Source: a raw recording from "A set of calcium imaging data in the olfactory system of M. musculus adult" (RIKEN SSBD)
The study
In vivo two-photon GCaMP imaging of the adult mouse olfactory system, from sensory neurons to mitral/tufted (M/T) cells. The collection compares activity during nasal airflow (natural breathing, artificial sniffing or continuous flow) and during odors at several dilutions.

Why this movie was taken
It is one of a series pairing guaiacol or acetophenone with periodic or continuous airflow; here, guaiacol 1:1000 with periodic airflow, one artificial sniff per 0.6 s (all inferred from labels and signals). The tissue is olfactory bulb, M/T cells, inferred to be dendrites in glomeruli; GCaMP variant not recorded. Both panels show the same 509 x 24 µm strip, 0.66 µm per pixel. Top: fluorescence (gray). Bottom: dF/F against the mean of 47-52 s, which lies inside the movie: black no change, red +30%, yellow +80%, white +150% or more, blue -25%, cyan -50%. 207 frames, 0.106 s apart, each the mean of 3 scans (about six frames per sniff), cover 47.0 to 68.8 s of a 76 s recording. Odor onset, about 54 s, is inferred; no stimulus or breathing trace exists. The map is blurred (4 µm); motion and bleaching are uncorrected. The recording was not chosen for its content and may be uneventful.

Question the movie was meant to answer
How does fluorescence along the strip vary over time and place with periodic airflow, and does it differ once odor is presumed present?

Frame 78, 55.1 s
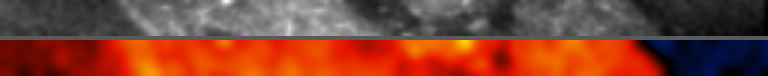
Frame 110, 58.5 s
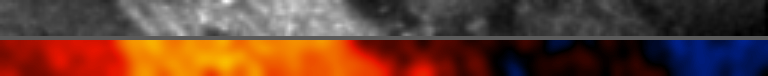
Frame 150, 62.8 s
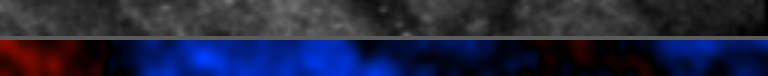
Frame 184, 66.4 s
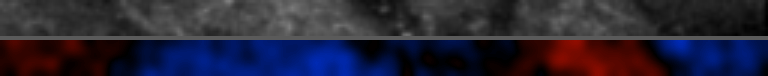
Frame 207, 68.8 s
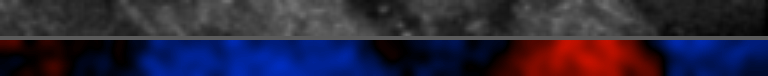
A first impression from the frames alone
Strongly driven tufts sink below their airflow floor and skip a sniff after the odor response. Frames: after a full-sized peak near 60.0-60.1 s, the bright tufts cross their mean near 60.5 s and fall to nearly 40% below it by about 61.2 s. They miss one airflow response, give a weak one, and resume from about 62 s, centred low. The middle and far-end tufts keep cycling, so airflow did not stop. Their airflow-only trough was only about 20% below the mean, so that trough was not the floor: these tufts probably carry tonic activity, or tonic calcium, that is withdrawn here. Inference: lingering inhibition, depressed transmitter release, adapted sensory neurons or an afterhyperpolarisation could all do this. Slow GCaMP decay would leave the signal high. A similar dip in the continuous-airflow companion trial argues against a dropped air pulse.

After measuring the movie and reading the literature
Glomerulus misses one air puff after odor
In four of four recordings with puffed air, all of one place in one mouse, a smell-processing unit driven strongly by an odor shows no visible response to the first air puff after the odor ends, dims below its usual between-puff level, and answers puffs at full strength again within about one to four seconds.

The deciding tests could not be run: these movies hold no sensory-axon recording, receptor block, dose series or stimulus trace. What follows is a well-repeated event in one place, with its cause open.

A large bright glomerulus answers each artificial sniff and is driven hard by odor. When the inferred odor period ends, it shows no visible response to the next air pulse. In 4 of 4 periodic movies there is exactly one gap over 0.9 s among 34-35 intervals, 1.27 s long and directly after the last odor peak. Signal sinks below every pre-odor value in 6 of 6 movies. In movie 152 the following responses are 0.39, then about 0.8, of normal, reaching 0.98 near 64.4 s; after acetophenone the first visible one is already 0.98 or 0.92. All movies share one field in one animal.

'Missing' has a limit. Injected responses half the normal size were seen at 3 of 4 timings, but those of 0.15 or less almost never; a residue of about 10% may survive after guaiacol.

The air did not stop: in guaiacol trials the other two glomeruli keep their rhythm and troughs. With continuous airflow the steady signal falls by about half. The tissue did not move sideways, and frame averaging cannot make a single gap at odor end.

One inference of the first reader needs correcting. With periodic air, troughs lie above the post-odor minimum simply because signal has little time to decay between sniffs, so they do not reveal tonic activity. The 2 of 2 continuous-airflow movies do suggest that ongoing activity is withdrawn. Five of six movies reach nearly the same minimum, but an early-decay fit gave differing floors, so full silence is unproven.

Sensory adaptation is my leading cause, at about even odds: the effect is local, graded and independent of airflow mode, and airflow responses are reported to begin in sensory neurons (PMC7378796). Local inhibition or an afterhyperpolarisation remain. Against simple adaptation, airflow responses come back quickly and overshoot to 1.2-1.4 after acetophenone, and a middle glomerulus driven by acetophenone does not undershoot. Signals late after guaiacol have not fully returned, and drift is uncorrected.

The nearest paper opened, PMC8059884, ties M/T suppression to reduced glutamate input. What remains is the post-odor loss of an airflow response for about one cycle. The probable source paper was unavailable and its Figure 8 may plot it. Imaging sensory axons in the same trial would separate adaptation from bulbar inhibition.

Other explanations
1. Lingering inhibition within the glomerulus or bulb (about 30%). For: 1-4 s recovery; neighbour x420 undershoots to about -0.30 for 2-3 s after acetophenone (driven to 1.5-2.0; 3 of 3 movies) but -0.15 to -0.21 after guaiacol (driven to 0.3-0.4; 3 of 3), partly scattered light. Against: no undershoot of middle and far-end glomeruli in periodic guaiacol trials, so not broad. 2. Afterhyperpolarisation or transmitter depression (about 15%): untested. 3. Dropped or weaker air pulse (3%): against it, neighbours keep time and amplitude in guaiacol trials, the undershoot occurs in continuous airflow, and the gap moves one cycle later in movie 147, where odor signals also start and end later. In acetophenone trials neighbours are odor-driven and are not clean controls. 4. Motion, focus, bleaching, blood absorption (2%): shifts at most 0.05 px in guaiacol periodic and 0.2 px elsewhere (movie 145's values were cut off in the output); sharp spatial boundary; recovery in seconds. Axial shift is not measured directly. 5. Slow indicator decay or saturation: would leave signal high; saturated pixels 0.05%.

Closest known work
Nearest opened: PMC8059884 (passages by keyword): M/T calcium suppression nearly always accompanied by a glutamate fall, discussed as sensory adaptation or lost ongoing drive. Same: loss of ongoing M/T signal. Different, and what is left as new: a post-odor loss of the airflow response itself for about one cycle, in one glomerulus, with both airflow modes. PMC7378796: sniff-locked OSN, mitral and tufted signals, GCaMP6f decay about 150 ms; no post-odor dip in passages read. PMC4219419: tufted fast on/off, no off responses; mitral off responses occasional; no undershoot in passages read. PMC13116878: basal glomerular activity partly airflow-evoked; long odor, not a seconds-scale dip. PMC3578271: juxtaglomerular OFF and odor-inhibited cells; different cells and sign. PMC4585128 (title and abstract opening; keyword search without match): habituation after 30 s odor ascribed to reduced peripheral input. PMC4463813 (abstract opening only): mitral afterhyperpolarisation. PMC3610170, PMC4672005, PMC11908152, PMC8127944, PMC3027679 (keyword searches): nothing matching in what was read.

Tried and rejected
Artefact tests: lateral motion, saturation, missing air pulse from neighbours, display offset (map against gray). Projection, averaging, excerpting: each frame averages 3 scans (0.106 s), about 5.7 frames per sniff; this cannot create one 1.27 s gap among 34-35 regular ones at odor end, in four movies. The 4 um blur affects only the map; I measured the gray panel, whose display black level is unknown, so percentages depend on it. The excerpt ends at 68.8 s, so full recovery of the guaiacol mean is not seen. Went against my reading: early-decay floors differ between movies; about 10% residual in guaiacol gap; weak sensitivity to small hidden responses; acetophenone overshoot and fast recovery; driven middle glomerulus without undershoot; late mean still -0.07 to -0.12 after guaiacol and continuous-airflow asymptotes below baseline, drift uncorrected; left area stays about +0.12 to +0.14 after guaiacol periodic. Deconvolution gave near-zero input in the missing cycle, but used that minimum as floor, so it is not independent.

